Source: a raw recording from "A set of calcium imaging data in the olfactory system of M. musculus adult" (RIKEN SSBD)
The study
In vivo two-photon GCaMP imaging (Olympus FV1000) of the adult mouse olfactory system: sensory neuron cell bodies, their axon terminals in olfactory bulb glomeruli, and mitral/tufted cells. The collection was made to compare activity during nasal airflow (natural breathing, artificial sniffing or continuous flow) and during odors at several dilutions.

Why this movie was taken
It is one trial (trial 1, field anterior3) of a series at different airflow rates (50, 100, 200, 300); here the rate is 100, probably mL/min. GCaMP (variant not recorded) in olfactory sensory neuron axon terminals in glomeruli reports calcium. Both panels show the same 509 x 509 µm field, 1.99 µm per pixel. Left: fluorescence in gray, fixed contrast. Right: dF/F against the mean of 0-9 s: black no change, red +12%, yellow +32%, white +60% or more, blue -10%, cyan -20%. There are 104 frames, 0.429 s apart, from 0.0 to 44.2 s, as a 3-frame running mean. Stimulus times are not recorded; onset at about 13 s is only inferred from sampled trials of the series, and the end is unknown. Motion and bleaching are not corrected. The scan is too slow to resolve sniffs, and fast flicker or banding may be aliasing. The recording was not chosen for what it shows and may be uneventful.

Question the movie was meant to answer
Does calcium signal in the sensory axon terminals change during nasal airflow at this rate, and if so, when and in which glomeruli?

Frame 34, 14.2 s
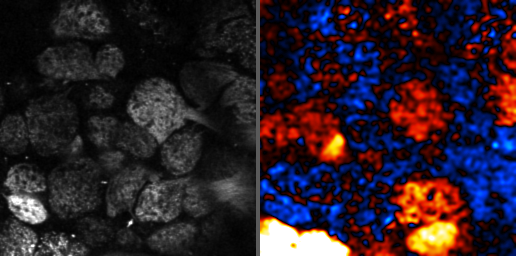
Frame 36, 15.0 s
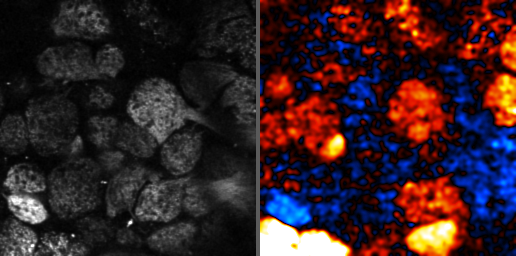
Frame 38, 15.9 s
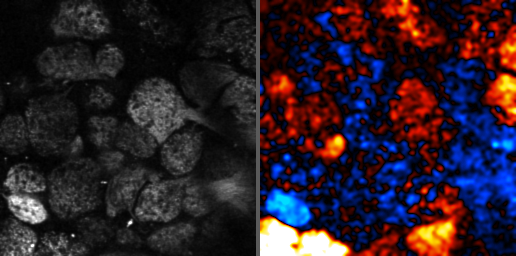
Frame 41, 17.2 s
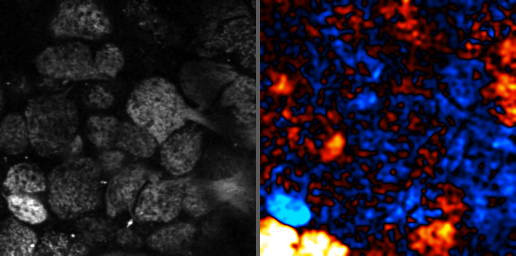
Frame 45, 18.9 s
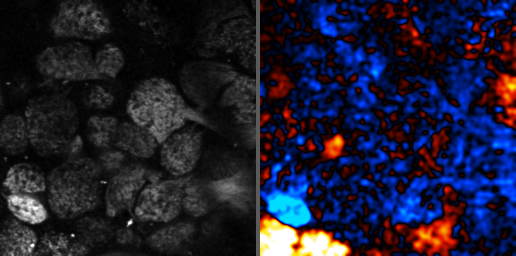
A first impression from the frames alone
One glomerulus loses terminal calcium signal during the stimulus while its neighbours gain it. Seen: within about 1 s of the evoked onset this glomerulus dims uniformly inside its own outline. By the measurements in the notes it is about 7% below baseline at 14.2 s and about 28% below near 22.3 s. It starts to recover within about a second of the apparent offset and is largely restored by 30 s, without a clear overshoot. Its partner stays near baseline early on, and sideways movement is too small to explain the fall. The notes report that the dip recurs in all five other trials and deepens with flow rate. Inference: these axons fire tonically at rest and the stimulus stops them. Clean airflow could flush out an ambient or self-produced odorant that normally drives this receptor, which would also explain deeper loss at higher flow and slow recovery as that odor returns. An inverse-agonist contaminant, altered breathing or presynaptic inhibition are alternatives. Lateral inhibition from the pair fits poorly, because the loss deepens while the pair's response shrinks.

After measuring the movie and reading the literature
Airflow dims one resting-bright smell-input glomerulus
In six of six recordings of the same brain field in what is presumably one mouse, air flowing through the nose made one smell-input cluster, the brightest at rest, lose about a fifth to two fifths of its calcium-sensor fluorescence, with deeper loss at higher nominal airflow, and recover afterwards; why is untested.

The cause is untested: the data hold no calcium-independent channel, no cell-body recording of this receptor's neurons, no filtered-air or no-flow trial and no breathing trace. What follows is one glomerulus in one field of presumably one mouse, in 6 of 6 movies.

Each glomerulus collects axons of sensory neurons sharing one odorant receptor (established knowledge). When airflow apparently begins at about 13 s, two neighbouring glomeruli brighten two- to four-fold, while the one beside them, the brightest at rest, falls by 28% over nine seconds and then recovers.

The fall is real. It is about 22 times baseline noise. Of 231 measurable blocks, the only seven falling by more than 15% in every movie lie on this glomerulus. Shifts of the size measured could cause 1%; blur would wash out its texture, whose contrast was kept; a bright bead hardly changed. Clipped pixels hide part of the fall. The running mean blurs timing but cannot make it.

Depth follows nominal rate: 21% at 50, 26-28% in three trials at 100, 36% at 200, 42% at 300. Only rate 100 is replicated.

The best reading, about 80%, is that these terminals hold raised calcium at rest and airflow lowers it. A nasal origin is somewhat favoured, about 55%. Simple flushing of an ambient odor, the first reader's idea, is not well supported: a sixfold higher flow did not speed the fall, about 10% after the first second at every rate. The slow time course does not help it, since one activated neighbour clears calcium equally slowly. A trace inhibitor in the air or lowered firing remains open.

Inhibition inside the bulb is also open, about 25%. Dip depth tracks the activated pair (r -0.955) almost as well as flow (r -0.998). The confinement to one outline speaks against it, yet the abutting upper glomerulus, which rises at 200 and 300, falls in three of four low-flow trials.

The dimmed glomerulus is not wholly alone. Another is below baseline in four of four trials at 50-100 and above it in two of two at 200-300, so airflow may be represented by falls as well as rises. That is a suggestion from one field.

The nearest paper opened, PMC13116878, reports tonic glomerular activity and slight changes of either sign across clean air and odor. Left as new is a large flow-graded fall in sensory terminals. Clean-air suppression of output cells is in print. I found no print report of the sensory version, but the likely source paper, whose Figure 1D probably shows this series, could not be read.

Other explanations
1. Presynaptic or lateral inhibition in the bulb, about 25%. The first reader's argument against it (dip deepens while the pair wanes) is weak, since a slow process deepens under sustained input. Across 6 movies the dip tracks the pair's amplitude (r -0.955) nearly as well as flow (r -0.998). Against: 7 of 7 strongly falling blocks lie on this glomerulus, and the abutting upper one rises at 200 and 300 (+11, +20%). But that neighbour falls in 3 of 4 low-flow trials, which speaks partly for spread or for a shared cause. Not excluded.
2. Altered breathing, about 10%. No breathing trace exists.
3. Focus change, under 5%. Contrast, bead and neighbours do not support it; axial movement was not measured directly. Sideways motion, under 1% (shift simulation).
4. Blood absorption, under 5%. It would not follow one border or reach -42%.
5. pH or temperature effect on the indicator, under 3%; neighbours should share it.
6. Bleaching, about 0-1%; it recovers.
7. Clipping of the 8-bit display makes the dip look smaller, not larger.

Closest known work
NEAREST OPENED: PMC13116878 (passages read). Tonic glomerulus-specific activity in awake mouse bulb, lowered by TTX, dichlobenil and nostril plugging; some glomeruli slightly increased or decreased across clean air (300 mL/min) and odor, with no significant clean-air change at group level. Same: tonic activity, glomerulus-specific change of either sign. Differs: Twitch-2B, minutes-long application, small changes, not sensory axons alone, no flow series. Left as new: a large, seconds-scale, flow-graded fall in sensory terminals, in one glomerulus of one field.

PMC7335155 (passages read): OMP-GCaMP3 terminals; inhibitory responses seen more easily in glomeruli than cell bodies. Differs: odors, airflow constant at 100 mL/min. It cites Inagaki et al. 2020 (widespread inhibition in mouse sensory neurons in vivo) and Pfister et al. 2020; neither opened.

PMC6597857 (passages read): clean-air inhalation suppresses some output cells (21 of 231 superficial tufted, 2 of 89 mitral). Differs: not sensory terminals.

PMC3578271 (passages read): odor-inhibited tonic juxtaglomerular neurons. Differs: odor, OGB-1 or Fura, postsynaptic.

PMC3027679 (passages read): rat mitral/tufted cells and LFP with nasal flow rate, including deodorized air. Differs: no sensory terminals.

PMC7378796 (passages read): sniff-locked sensory terminals. PMC5676773 (abstract only): odor inhibition of tonic fly sensory neurons.

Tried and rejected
Drift, duplicate frames, clipping, bleaching, global brightness, simulated shift and blur: none explains the dip. Could processing produce it? The 3-frame running mean can smear timing by about 0.4 s, so sub-second onset lags (0.4-0.9 s) are not interpretable, but it cannot create a nine-second fall. Gamma, clipping and unsubtracted offset alter size, not sign. The movie is a single optical plane, and no projection is described.

Withdrawn by me: slow time constants as support for wash-out (left pair member decays slowly too; fall no faster at high flow), and "unchanged outline" at rate 300 (area +9%). Recovery time constants vary 2.9-7.4 s with trial and fit window and are not used. Beads at (32,245) and (72,235) are on or beside the activated pair; (104,181) is noisy (-13 to +7%); the background ROI is too dark (F 0.006). Rejected: the first reader's argument against lateral inhibition, and any claim that only one glomerulus ever falls. Ten searches found no report of airflow-suppressed sensory terminals; the likely source paper and PMC7744432 could not be read.

